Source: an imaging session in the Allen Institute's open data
# Inhibition in the visual cortex of a mouse that kept running and stopped answering

This mouse ran through 88% of an hour-long visual task, at a median of 49 cm/s, and halted mainly to lick for water. Running was therefore the usual condition of its visual cortex, and a stop was an event. At those stops nearly the whole recorded inhibitory population dimmed together. In the last quarter of the hour the mouse ran as fast as before but let most rewards go by, which separates two things that often decline together: moving and doing the task.

The inhibitory cells kept signalling the picture changes that the mouse now left unanswered, about as strongly as before. What weakened was something else. Close to the brain surface lay a group of cells that became active between pictures, took seconds to recover from a stop to drink, and lost about two-fifths of their between-picture climb late in the session. They are the most distinctive part of this circuit, although the recording gives reasons not to call them attention cells.

## The circuit and the task

Inhibitory neurons in the cortex divide their work. From other studies, parvalbumin (PV) cells inhibit the cell bodies of excitatory neurons, and somatostatin (SST) cells inhibit their dendrites. Cells containing vasoactive intestinal peptide (VIP) mainly inhibit SST cells and are inhibited by them in return. Layer 1, the thin sheet under the surface, has its own inhibitory cells, many marked by the gene NDNF. In this mouse all these classes were targeted with one calcium indicator, jGCaMP8s. They cannot be told apart here, so every assignment of a cell type below is a guess.

The account covers 355 active, well-imaged cells, of 540 detected in primary visual cortex, in eight planes from 44 to 294 µm deep, each imaged about 11 times a second. That spans layer 1 and most of layer 2/3. Activity is given as a percentage of a cell's baseline fluorescence, an indirect and somewhat slow measure of firing.

The mouse, a four-month-old male late in training, watched one of eight familiar photographs flash for 250 ms, with 500 ms of grey between flashes. The picture repeated and then changed, and a lick within 750 ms of a change earned water. Licking too soon postponed the change. Five minutes of grey screen came before and after the task, and a short film closed the session.

For 46 minutes the mouse answered 93 of 117 changes (79%). It was impulsive, also licking at about 27% of eligible repeats. It then answered 8 of 26 changes, rallied for two and a half minutes (11 of 15), and answered only 3 of 26 in the last six minutes, while still running at 49 cm/s. Speed probably cost it rewards. The faster it was going, the later it licked (rank correlation 0.64), and 21 of its 46 misses before those last minutes were licks that came just too late.

## Nearly half the cells climb between pictures

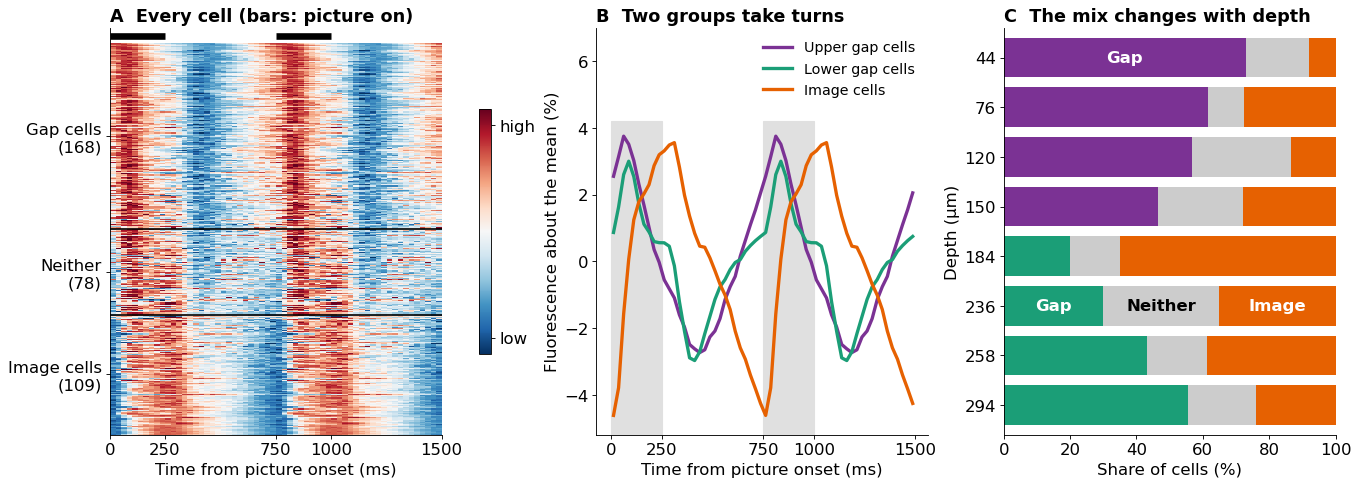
During steady running, the flashes drove two groups of cells in alternation. In 168 cells (47%), called gap cells here, activity climbed through the grey interval, peaked about 90 ms after the next picture appeared, and fell to a low about 430 ms after that picture's onset. In 109 cells (31%), called image cells, activity rose with the picture, peaked at about 260 ms and decayed through the gap. The other 78 showed no clear trend in the gap. With flash times scrambled, no more than 18 cells passed as gap cells. The climb belonged to the cell bodies, being almost absent from the surrounding mesh of fibres.

The groups are two sides of a continuum, but each cell held its place on it: the size of the climb correlated at 0.96 between the earlier and later parts of the task. Image cells also kept a fixed order. They reached half their peak at a median of 78 ms, with the middle 80% spread from 47 to 149 ms, and that order repeated between halves of the task (rank correlation 0.91).

Gap cells made up 73% of the cells at 44 µm, only 20% at 184 µm, and 56% again at 294 µm. The 93 upper gap cells (150 µm or shallower, a line drawn after seeing the data) and the 75 lower ones behaved differently enough to be treated separately.

VIP cells are known to ramp up between familiar pictures in this task and to be suppressed by the pictures themselves (Garrett and colleagues, 2020, PMC7043888). Some upper gap cells are probably VIP cells. Their abundance in the topmost plane suggests that other layer 1 cells share the rhythm. Image cells probably include SST and PV cells, driven by the excitatory neurons around them.

## Near the surface, the climb looks like escape from suppression

A cell that ramps up before a predictable picture may seem to be expecting it. The upper gap cells allow a simpler account. Of these, 61% were more active in both long grey periods than in the neighbouring minutes of the task, against 37% of lower gap cells and 5% of image cells. The mouse ran faster on grey, but at matched speeds more than half of the upper gap cells still preferred it. The first grey period came before the day's first flash. When the flashes finally ended, a single event, the upper gap cells climbed past the moment when the next picture was due, levelled off about a second later some 17% above their task level, and stayed there for several seconds. No flash was skipped during the task, so a contribution from expectation remains untested.

The upper cells' climb shrank from 3.8% to about 1% when the mouse stood still, while lower gap cells kept about two-thirds of their climb and image cells about half their response. In the VIP study above, clear ramping persisted in stationary mice, though the comparison here rests on only 15 long pauses, mostly spent licking. The slight surge in speed that the mouse made in each gap did not explain the climb, which was almost as large in gaps when it slowed down (4.0% against 4.8%). In lower gap cells, much of the climb was a recovery from a sharp dip that followed the picture's disappearance.

For upper gap cells, the probable mechanism is a steady drive during running that each picture interrupts through inhibition. Other work offers a route: VIP and SST cells prefer weak and strong contrast respectively (Millman and colleagues, 2020, PMC7591255), and in auditory cortex SST cells control the sensory responses of NDNF cells (Abs and colleagues, 2018, PMC6226614). The two groups here were not a simple seesaw, however. During the film, time courses were similar among upper gap cells (mean correlation 0.35) and among image cells (0.43), but unrelated between the groups (0.04), not opposite. Each group probably has inputs of its own.

## A stop turns down almost the whole population

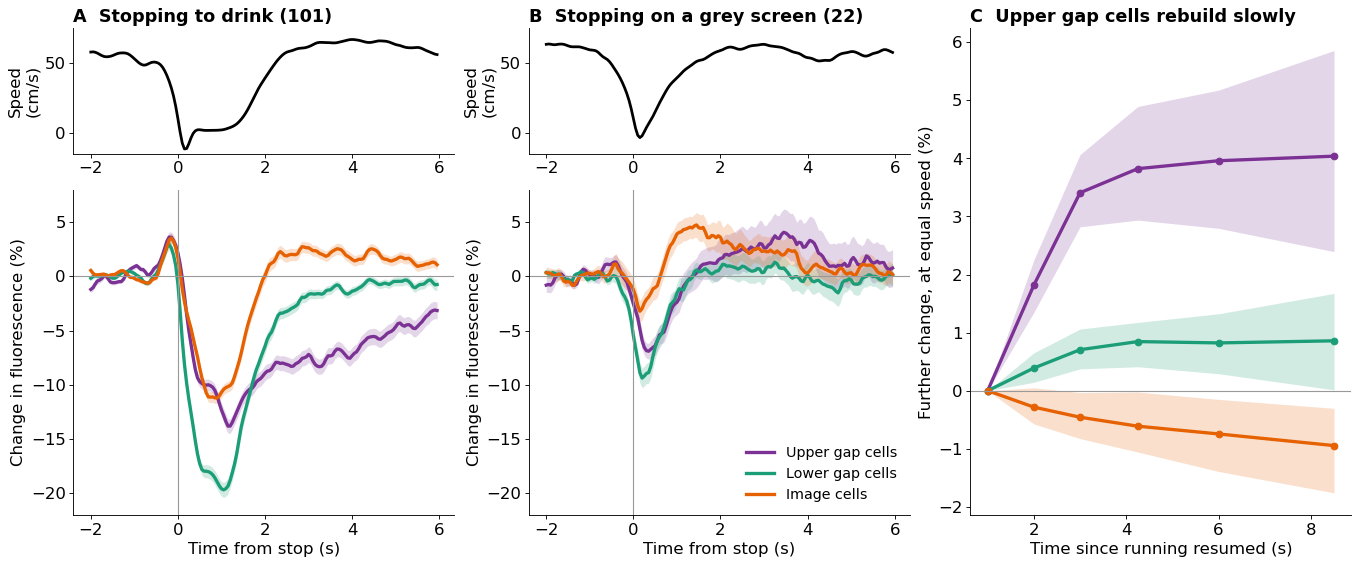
When the mouse halted to drink, 326 of the 355 cells (92%) reliably lost activity, and four gained it. The average fall was 13%, about twice the average response to a new picture. Lower gap cells fell furthest, by about 20%. (In the figure, the small peak just before a rewarded stop is the response to the changed picture.)

Water was not needed. In 260 stops with an unrewarded lick, the early fall was 7.8%, against 8.0% in rewarded stops, and much the same cells took part (correlation 0.85). Pictures and licking were not needed either: 22 stops on the grey screen with no lick produced a 5.2% fall. The 23 lickless stops during the task, which were briefer, gave a weaker fall of 2.2%.

A shift of the brain during braking should brighten some cells and dim others. Instead, 346 cells dimmed in uncorrected fluorescence and none brightened, and 294 still dimmed with all the surrounding glow subtracted. Locomotion was so widely represented that 20 random cells accounted for 56% of the variance in running speed in held-out stretches of the task, and all cells together for 85%.

Running is known to raise the activity of VIP, SST and PV cells during visual stimulation (Pakan and colleagues, 2016, PMC5030095). This session shows how quickly that support goes, with population activity in every plane trailing speed by about 0.3 s or less. The likely cause is the withdrawal of shared excitation, from movement-related inputs and local excitatory cells. More surprising is the near absence of cells that brightened with water, since reward activates most VIP cells across the cortex in an auditory task (Szadai and colleagues, 2022, PMC9683790). Here every drink came with a stop, which could have hidden such a response.

## Cells near the surface recover slowly from a drink

The population fell together but did not come back together. Between 1 and 2.5 s after it set off again from a drink, the mouse was running faster than before the stop. Image cells were already 2.3% above their earlier level, and lower gap cells were only 1.2% below theirs. Upper gap cells were still 7.3% down, and 72 of the 93 were reliably depressed, while their neighbours in the same planes had on average recovered. The deficit among gap cells shrank with depth, from 9% at 44 µm through 5% at 184 µm to nothing at 258 µm.

Across 485 bouts of running, upper gap cells gained a further 3.8% between the first and fourth second at equal speed (right-hand panel above), and they built up after unrewarded stops too. Lower gap cells gained 0.8%, and image cells lost a little. Lower gap cells thus reflect mainly whether the mouse is running now, while upper ones also reflect how long it has been running.

A large deficit followed only long stops. The usual unrewarded stop, lasting half a second, left 1 to 2%, longer ones left 4.0%, and brief stops on the grey screen left none. Water may add to it, but its share cannot be separated out, because drinks lasted three times as long as the usual stop and always followed a change of picture. A slow build-up might look like a growing urge to lick, but the level of these cells did not predict a lick at the next flash (0.50 on a scale where 0.5 is chance). One guess is that they follow a slow neuromodulator such as acetylcholine, whose receptors differ among inhibitory subtypes (Bugeon and colleagues, 2022, PMC9279161). Slower calcium handling in these cells could also contribute.

## The cells know which picture is showing

The large shared swings did not erase visual detail. Activity depended on which picture was showing in 315 cells (89%). A typical cell's profile across the eight pictures correlated at 0.82 between the two halves of the task, against 0.14 between different cells. Only 54% kept the same single favourite, but interleaved samples from the same period agreed little better (58%). The swaps therefore mostly reflect near ties and noise, with only slight drift in preference.

On held-out repeats, a linear readout named the picture 67% of the time from 20 random cells, 84% from 40, 93% from 80 and 99% from all of them, where chance is 12.5%. Twenty image cells (82%) did better than twenty gap cells (53%). A readout fixed in the first 20 minutes was still 90% correct in the last six. These scores benefit from calcium carried over between repeats, but the rise evoked by the first flash of a new picture alone identified it 93% of the time.

Inhibition here therefore has a different pattern for each scene. Each cell probably pools a somewhat different set of excitatory neighbours and inherits their biases. Even gap cells carry this information, as they would if the inhibition they receive depends on the picture.

## Ignored changes are signalled about as strongly as answered ones

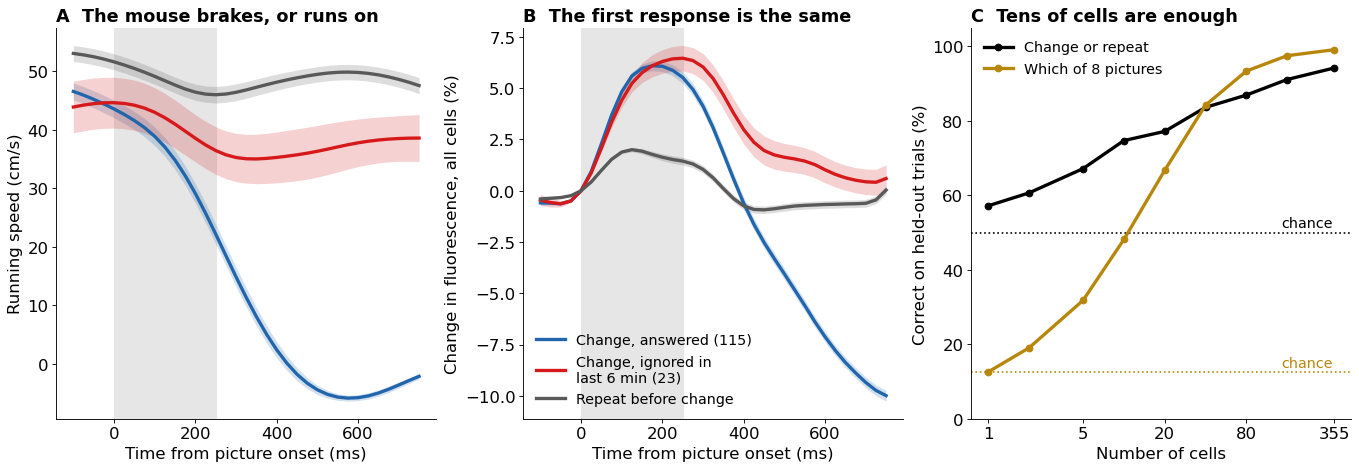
A new picture raised population activity by 5.6% at 100 to 300 ms after onset, against 1.6% for the repeat just before it. In all, 216 cells (61%) were reliably more active for a picture when it was new than when the same picture was repeating, and none was reliably less active. The share reached 88% in the two deepest planes. These are upper estimates, because the surrounding fibres carried the boost too: with all their glow subtracted, it remained reliable in a third of the cells, and in 44% of the deepest. The boost lasted one flash. On 33 misses that the mouse ran straight through, the response dropped from 5.5% to 2.0% at the first repeat.

Changes that the mouse answered evoked 5.5%. The 23 it ignored in the last six minutes evoked 5.9%, a ratio of 1.08 (95% interval 0.88 to 1.28). In the first 200 ms, before most braking, the ratio was about 0.9, also indistinguishable from one. The two traces parted clearly only after about 250 ms, as braking pulled activity down on answered trials. A readout of all cells told changes from repeats with 94% accuracy, and 40 cells reached 84%. The full readout caught 22 of the 23 ignored changes. The new picture could be named on 19 of them, not reliably worse than on answered ones (107 of 115).

In the first 46 minutes, the early response did modestly separate hits from misses (0.67, where 0.5 is chance), but it was if anything larger on misses, and picture identity and running speed alone did at least as well (0.73). Nor did the late changes pass wholly unnoticed. The mouse was running at 19 of the 23, and it slowed after 17 of those, by a median of 8 cm/s over all 19, whereas repeats in the same minutes left its speed unchanged.

The probable source of the boost is adaptation. Inputs carrying the repeated picture weaken, and a new picture arrives through fresh ones, whether or not the mouse acts on it. The late failures to lick therefore probably arose beyond this early visual signal, though the excitatory cells that carry it onward were not recorded.

## The climb near the surface fades late in the hour

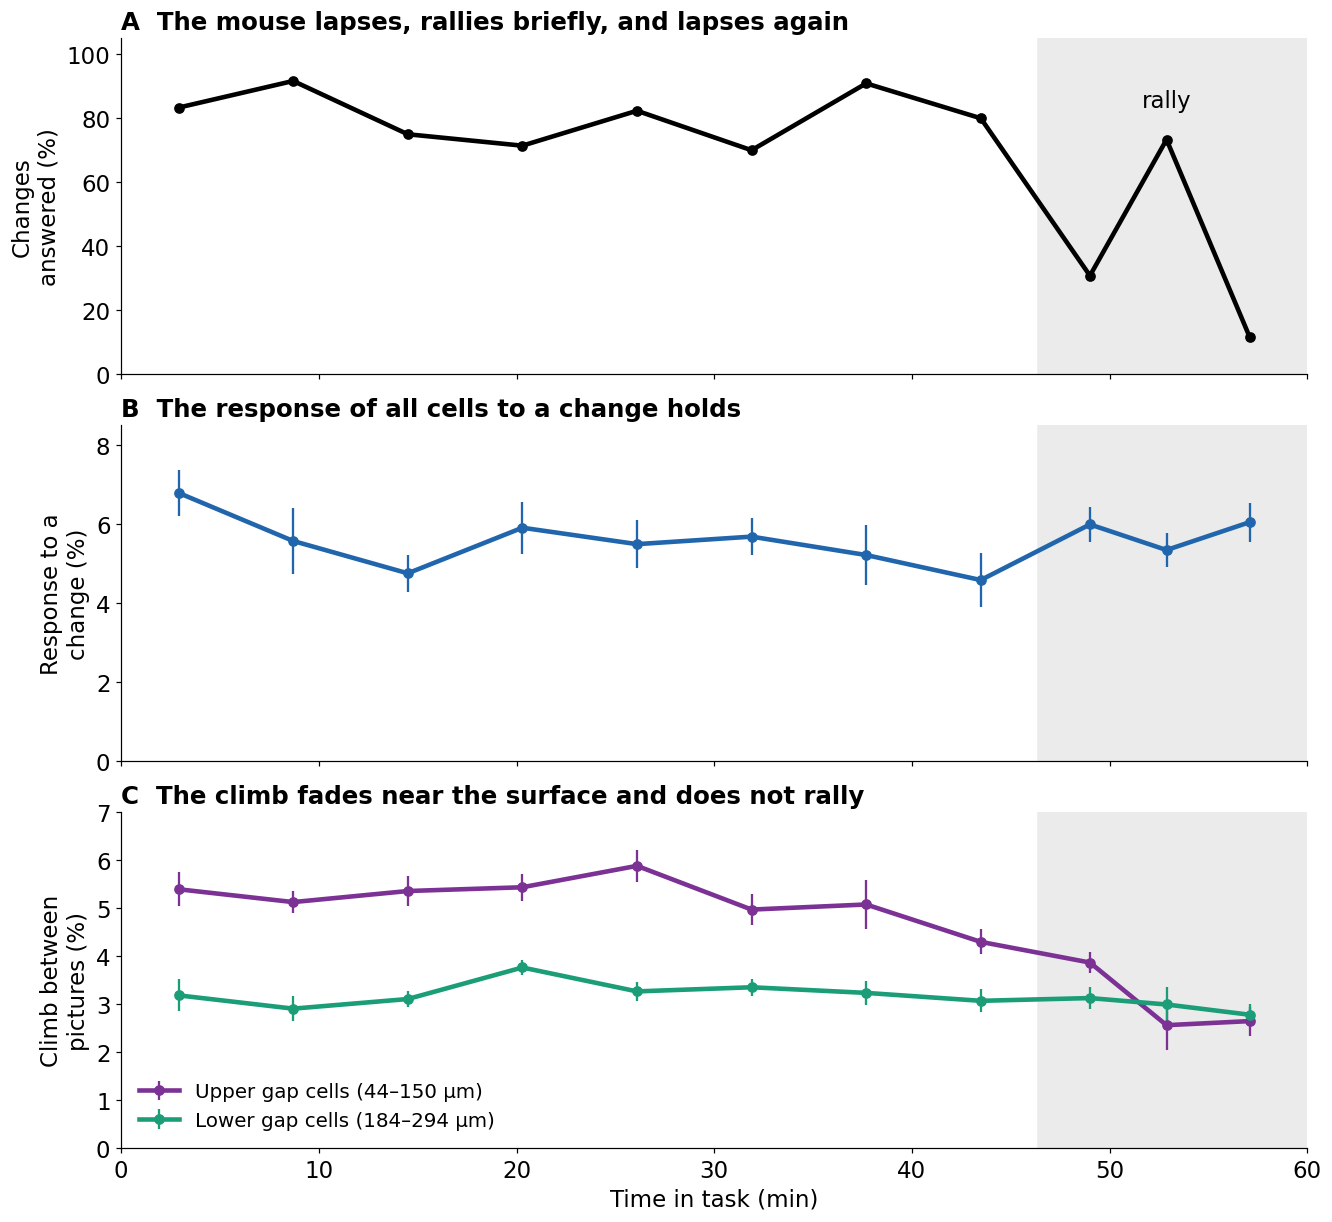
One signal did weaken. In 74 upper gap cells identified from the first 20 minutes alone, the climb between pictures held at about 5% for 40 minutes and then sank to 3% or less. It fell in 70 of the 74 cells and in all four upper planes. With picture and running speed allowed for, the loss was 1.8 percentage points (95% interval 1.1 to 2.6). The fade was part of a general quietening of these cells, whose average activity during running fell by about 9% of baseline. In 45 lower gap cells chosen the same way, the average held and the climb barely moved, from 3.3% to 3.0%.

Fading optics are an unlikely full explanation. Image cells in the same upper planes kept most of their response (5.4% to 5.1%). The upper gap cells themselves still distinguished changes from repeats at least as strongly. On the final grey screen they brightened to about their mid-task level, though they stayed a tenth dimmer than on the first grey screen.

It is tempting to read the climb as attention to the task, but the mouse's brief rally argues against that. While it answered 11 of 15 changes, the climb stayed low, at about 2.5%. Frequent drinks account for part of this, but even well away from them it reached only 3.6%. The mouse could do the task without a strong climb. The fade matched the loss of impulsive licking better, as licks at repeats fell from 27% to 6% after minute 46. Yet it began a few minutes earlier, and it matches elapsed time and water drunk as well. My guess is that the upper gap cells follow a slow state, such as thirst or arousal, that running speed does not reveal. One decline in one mouse, with no pupil measurement, cannot settle which.

## What this suggests about the circuit

In this session, inhibition in the upper visual cortex carried three things at once: a stable description of the picture and its changes, a fast and nearly universal dependence on running, and a slower component concentrated in the top 150 µm. If the upper gap cells are VIP and layer 1 cells, that slower component is placed to regulate the top dendrites of excitatory neurons, where feedback from other areas arrives. The animal's recent history could then alter how the cortex receives feedback while leaving its first response to the world largely intact. Testing that idea requires the cells' molecular identities and a recording of the neurons they inhibit.

